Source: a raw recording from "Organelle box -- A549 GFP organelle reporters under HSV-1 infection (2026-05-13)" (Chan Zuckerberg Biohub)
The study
Live A549 human lung adenocarcinoma cells, each well carrying one GFP-tagged organelle marker, were left uninfected or infected with mCherry-tagged herpes simplex virus 1 at MOI 3 and imaged on a spinning-disk confocal every 3 hours. The collection allows organelles to be compared with and without infection.

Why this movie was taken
It is one uninfected control field (well A5) for the RPL36 marker; infected fields come from well B5. Four panels show the same field. Top left: GFP-tagged RPL36 (ribosomes), a maximum projection that may not span the cells' whole depth. Top right: label-free phase, one plane. Bottom left: the virus's mCherry channel, one plane; no virus was added here. Bottom right: Hoechst (DNA), one plane. There are 8 frames, at 0 to 21 h after virus was added to the infected wells; 0.352 µm per pixel. Fluorescence is reduced in size, with gamma 0.7 and fixed contrast; the brightest parts can saturate. Bleaching, drift and focus are uncorrected. Cells can move, divide or detach unseen between frames, and fields of one well may overlap. Nobody chose the field for what it shows.

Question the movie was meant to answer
How do the ribosome marker, nuclei, and cell number and shape behave over 21 h without infection, as a baseline for the infected wells?

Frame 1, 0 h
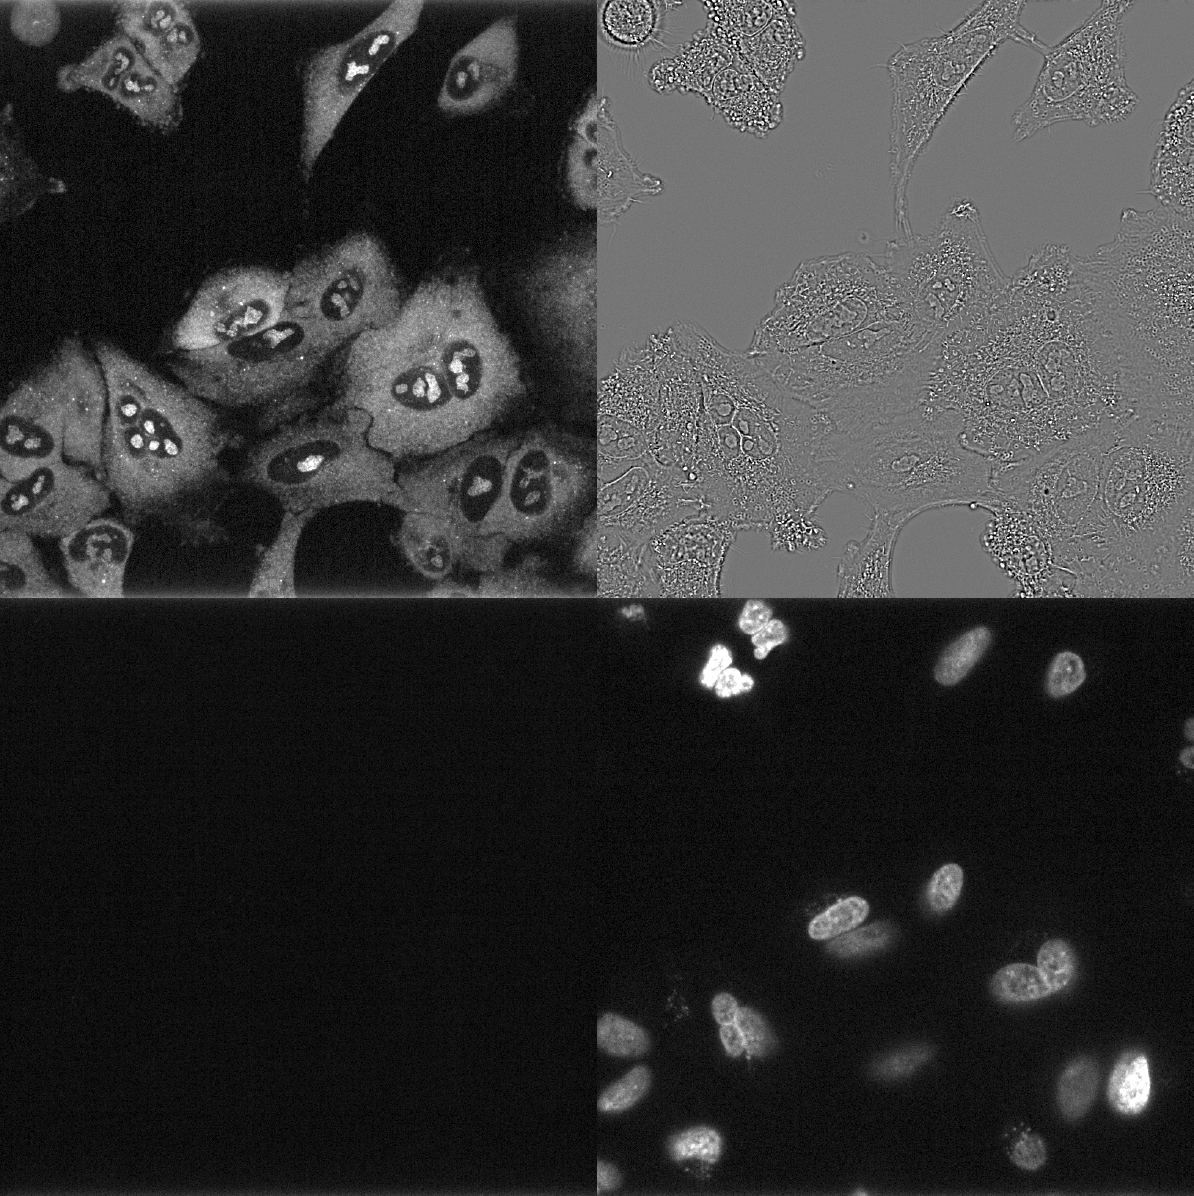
These A549 lung carcinoma cells are actively making ribosomes, and tagged RPL36, a protein of the large (60S) subunit, marks both ends of that process. Ribosomal proteins are known to be made in the cytoplasm, imported into the nucleus and assembled with rRNA in nucleoli, after which subunits are exported to translate mRNA. RPL36 fits that route here: it is concentrated in one to several compact or lobed nucleoli per nucleus, sparse in the surrounding nucleoplasm, and spread through the cytoplasm. The signal shows where the protein resides, not how fast ribosomes are made or used.

HSV-1 takes over host translation and remodels the nucleus, so this well tests what nucleoli, nuclei and cell number do without virus; the mCherry channel is empty, as expected.

Most cells are in interphase, spread flat in a loose patch with open substrate for migration and growth. The population is already uneven: some cells appear to have two or more nuclei, and a small cluster at the upper edge has strongly lobed, Hoechst-bright nuclei, perhaps from earlier failed divisions. One rounded corner cell, held by fine retraction fibres, has a small irregular DNA patch and no distinct nucleoli; it is probably in mitosis, although a detaching or dying cell could look similar.

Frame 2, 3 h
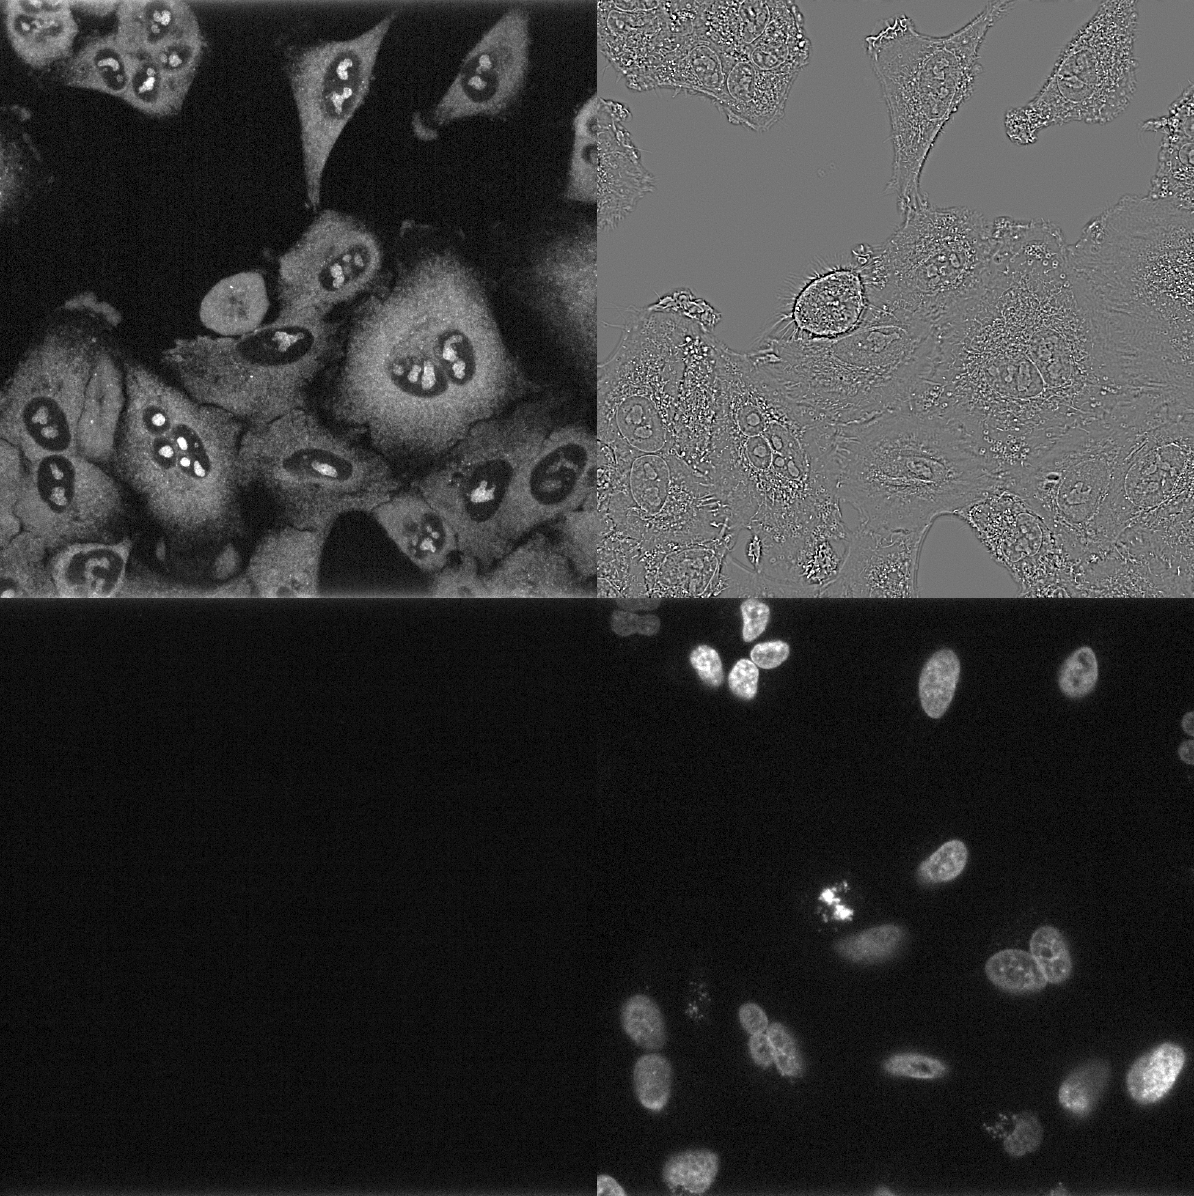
Cell division is cycling the nucleoli apart and back together. Beside the central cells, an interphase cell has rounded up on retraction fibres. Its RPL36 is now diffuse, with no nucleoli or dark nuclear outline, and its DNA forms bright, irregular clumps. This is probably mitosis: CDK1 is known to silence rRNA transcription, so nucleoli disperse, and nuclear envelope breakdown lets nucleoplasm and cytoplasm mix. The scattered Hoechst specks leave the stage unclear, and death is not excluded.

The rounded corner cell has been replaced by a spreading cell or pair with two dim nuclei and visible nucleoli, which supports the mitotic reading, though the division went unseen. The upper cluster's four lobed, bright nuclei have become smooth, separate ovals. They were therefore probably recent sister pairs reshaping in early G1 rather than products of failed division, correcting my first note.

The central two-nucleus cell and the three-nucleus cell to its left remain multinucleate, with prominent nucleoli. mCherry stays empty, so infection explains none of this.

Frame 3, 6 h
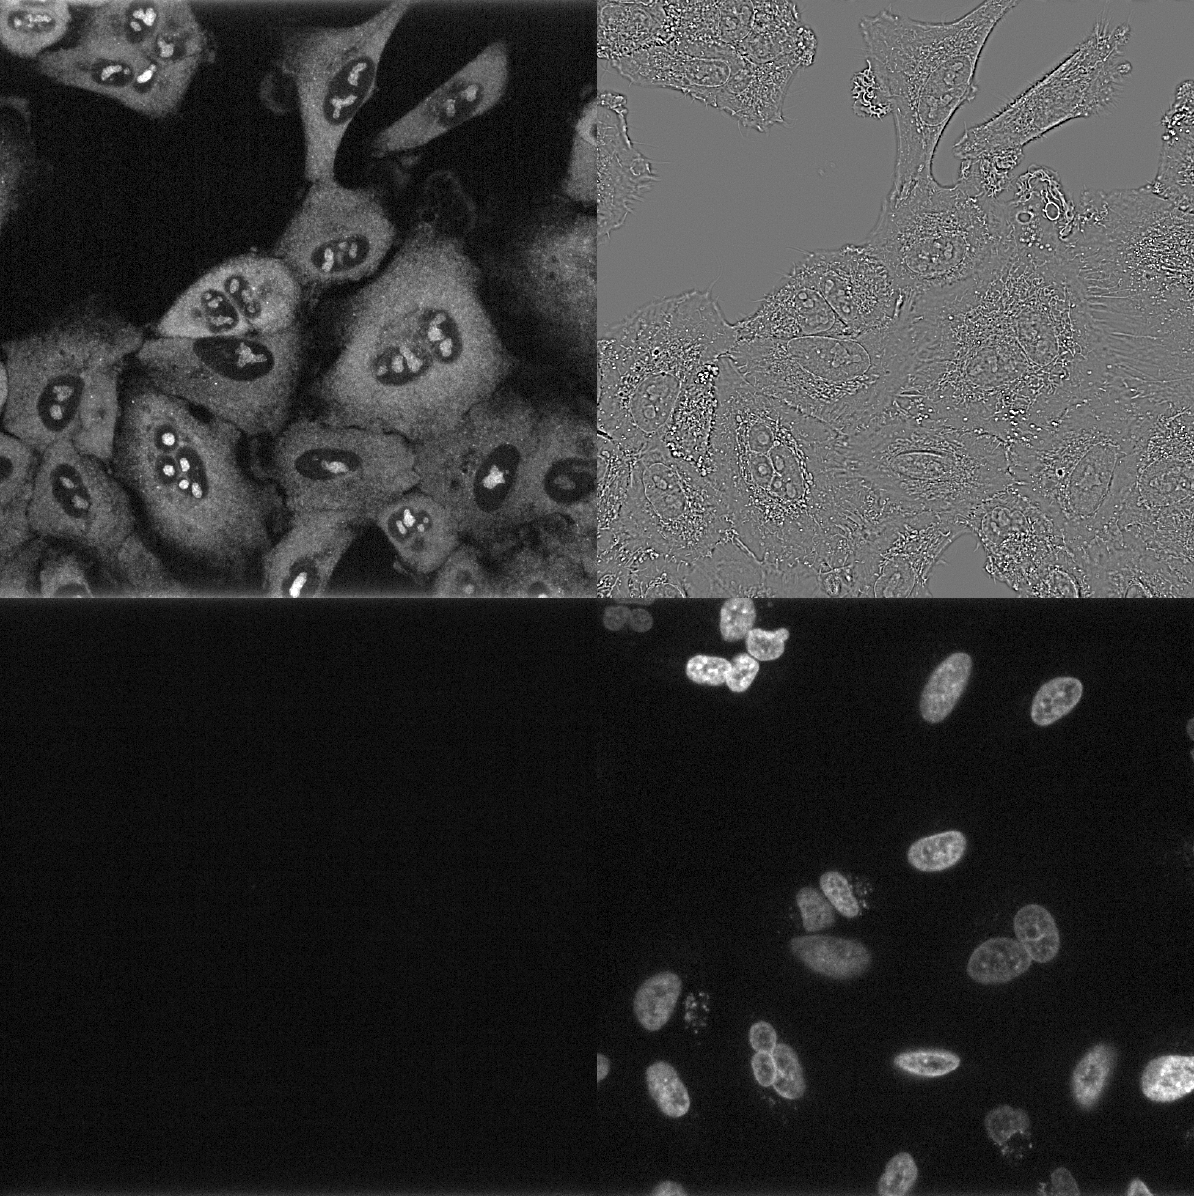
The cell that had rounded up beside the central cells has finished dividing and is rebuilding its ribosome factories. In its place lie two closely apposed, smaller nuclei, with a faint phase boundary between them that suggests cytokinesis. Each again excludes RPL36 from its nucleoplasm and holds several small nucleoli. This supports mitosis over death: CDK1 inactivation is known to let rRNA transcription resume and nucleoli reform as nuclear envelopes close. The pair's brighter cytoplasm may mean only that it is still compact and thick.

Hoechst specks lie beside both daughter nuclei, so at least some of the 3 h specks were probably cytoplasmic puncta rather than stray chromosomes.

In the upper cluster, nuclei have become notched and lobed again, so shape alone does not mark early G1; it fluctuates, perhaps through crowding or nuclear mechanics. The nuclei fully in view are still small, about 130–150 µm² against 240–340 µm² for most single interphase nuclei here, so they may still be young sister nuclei.

The upper-right cell has elongated and moved toward the patch, while the multinucleate cells keep their nuclei and prominent nucleoli. mCherry remains empty.

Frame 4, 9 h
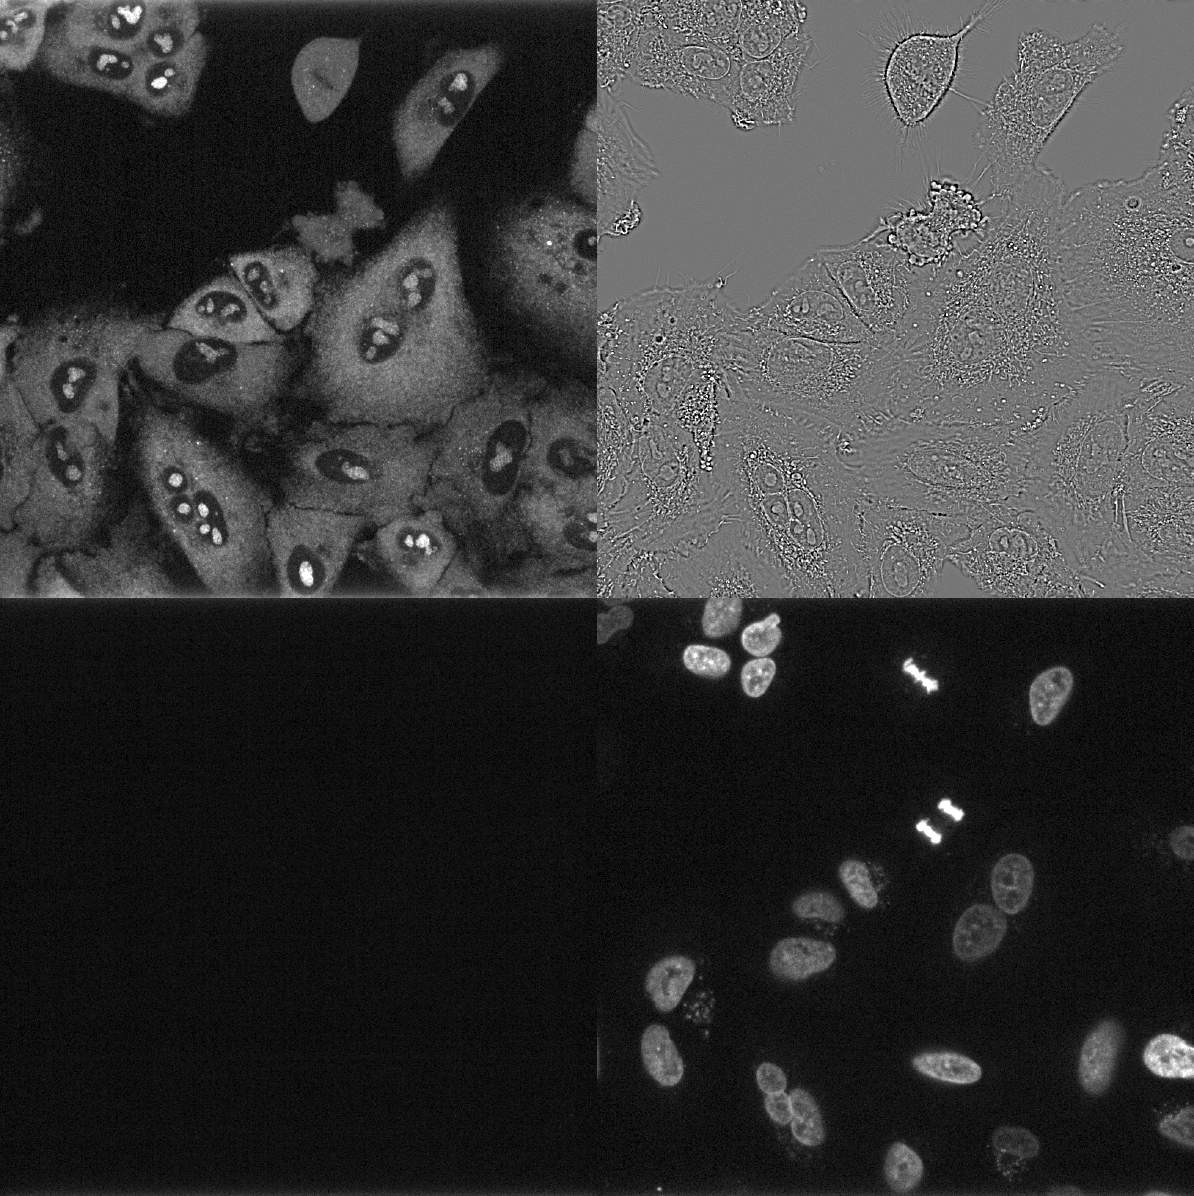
Two neighbouring cells have entered mitosis since 6 h and sit at successive stages. The elongated cell at the top has rounded up on retraction fibres, and its chromosomes form a single metaphase-like plate. RPL36 is diffuse in it, with no nucleoli, and dims along a slit matching the plate, probably because packed chromatin excludes ribosomes. The cell below has two parallel, separated DNA bars, so its sister chromatids have parted: late anaphase. Its two-lobed, blebbing body suggests a contracting cleavage furrow; cortical blebbing is known during cytokinesis. Its lower RPL36 signal need not mean ribosome loss, since the projection may miss part of a rounded cell.

The earlier daughters now have a sharp border and more widely spaced nuclei, strengthening the case for completed cytokinesis. They hold fewer, larger-looking nucleoli, consistent with small ones fusing in G1.

The upper cluster's nuclei have moved apart, though one keeps its bud. The multinucleate cells remain in interphase, and mCherry stays empty.

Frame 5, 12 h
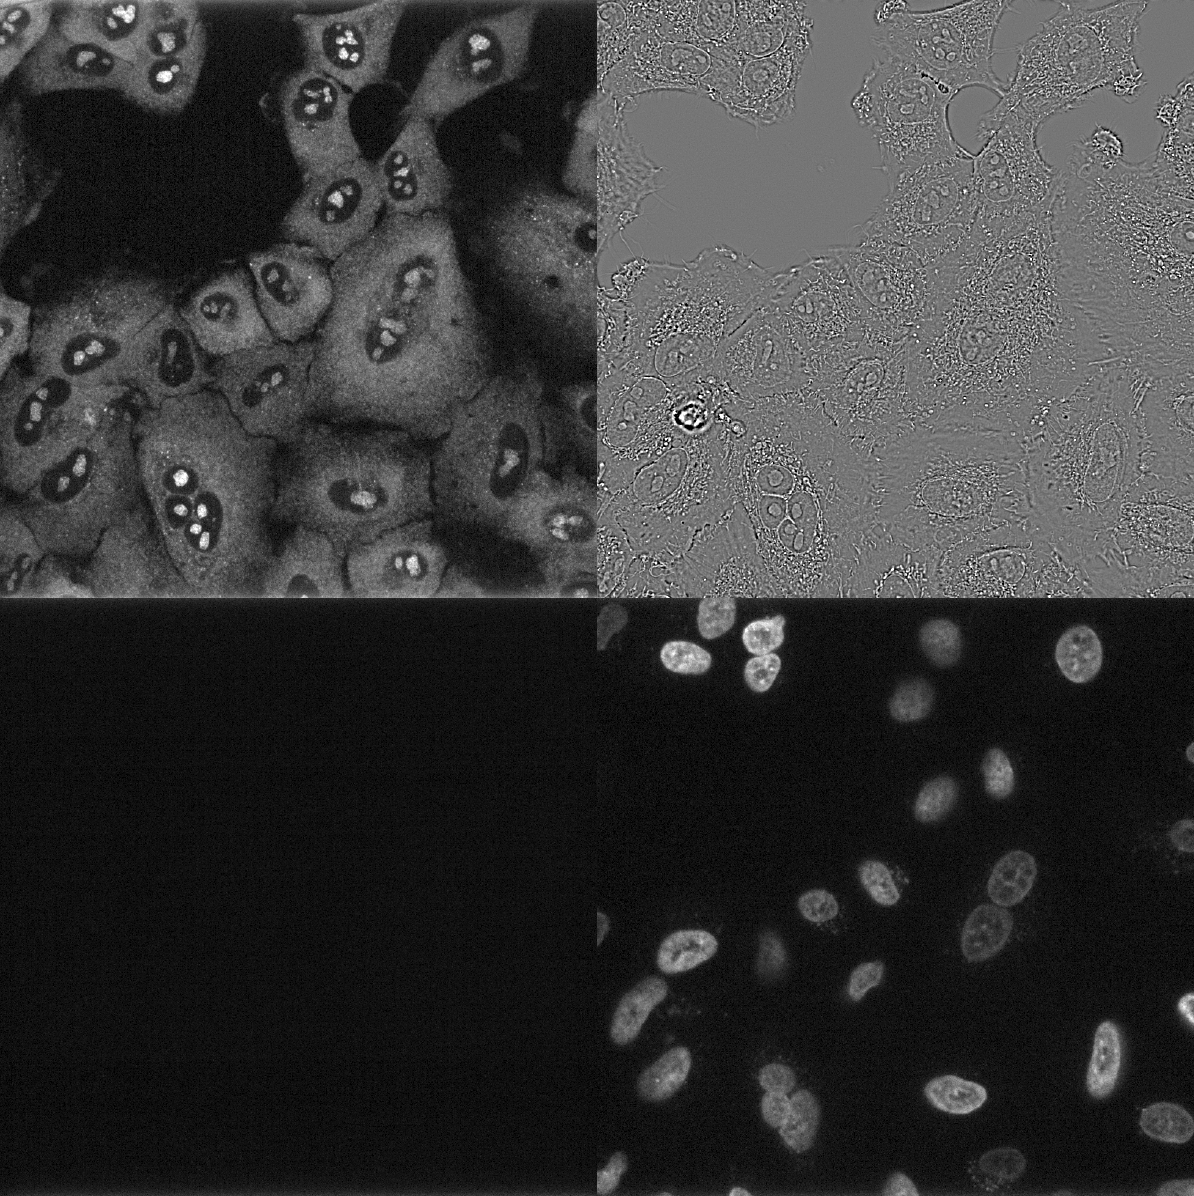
Both mitoses seen at 9 h have now produced daughters, which have re-entered interphase and are making nucleoli again. Where the metaphase and anaphase cells stood, four flat cells each have one nucleus. Their positions suggest an upper and a lower sister pair. Hoechst shows soft ovals instead of dense bars, so the chromatin has decondensed, although focus may add to the dimness. RPL36 is again excluded from the nucleoplasm and concentrated in several nucleoli per nucleus. Chromosome segregation, envelope closure, nucleolar reassembly and respreading therefore all fit within 3 h in the metaphase cell.

Just below the older daughters, two nuclei of roughly 130–150 µm² flank the place of one of about 300 µm². That cell probably divided unseen, though migration could also explain it.

The older daughters' cytoplasmic RPL36 has fallen by about a third since 6 h, toward their neighbours' level, while the field barely dimmed; this supports thickness as the earlier cause.

A narrow cell squeezed between the left-hand cells and the three-nucleus cell has collapsed. From 0 to 9 h it held cytoplasmic RPL36 and a cluster of Hoechst specks but showed no nucleus or nucleolus, and it shrank into a granular strip. A refractile body with RPL36 spots now stands in its place, so an anucleate cell or fragment has probably died. Without a nucleus it could not make new ribosomes, but why it lacked one is unknown.

The new cells extend the patch into open substrate. The multinucleate cells persist, and mCherry stays empty.

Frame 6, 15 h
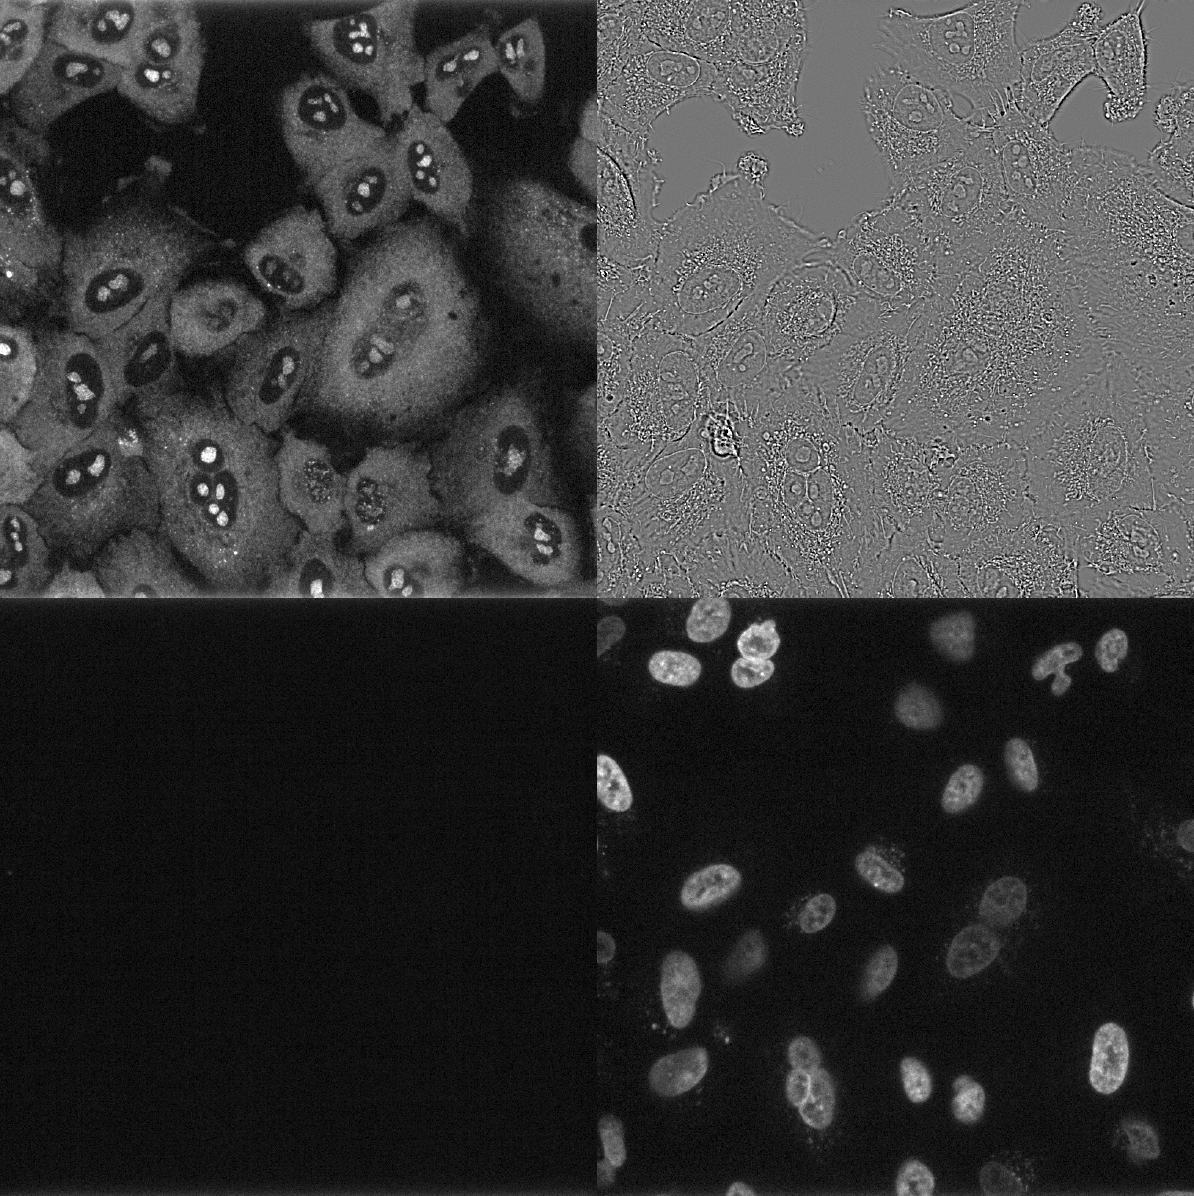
Two more interphase cells have divided between frames, and their daughters show successive steps of nucleolar rebuilding. Where one flat cell lay right of the three-nucleus cell, two smaller cells sit side by side. Their RPL36 forms many small nuclear grains against a poorly cleared nucleoplasm, as expected just after mitosis, when nucleoli are reforming and nuclear import is removing cytoplasmic proteins. The upper-right cell is also replaced by two small cells, but these already have compact nucleoli and dark nucleoplasm, so they probably divided earlier in the interval. One has a deeply branched nucleus, perhaps from chromosome missegregation or uneven envelope reassembly; nuclear mechanics could also shape it.

A left-hand cell has moved its nucleus and a broad lamella into the open substrate, so migration as well as division is filling the gap.

The older daughters remain separate cells, but the left one has drawn in and RPL36 barely marks its nucleoli, now no brighter than its cytoplasm. Its Hoechst nucleus is still a smooth interphase oval, so this is not mitosis; thicker cytoplasm in the projection probably masks the nucleoli.

The multinucleate cells still have not divided, and the upper cluster's bud persists. mCherry shows no infection.

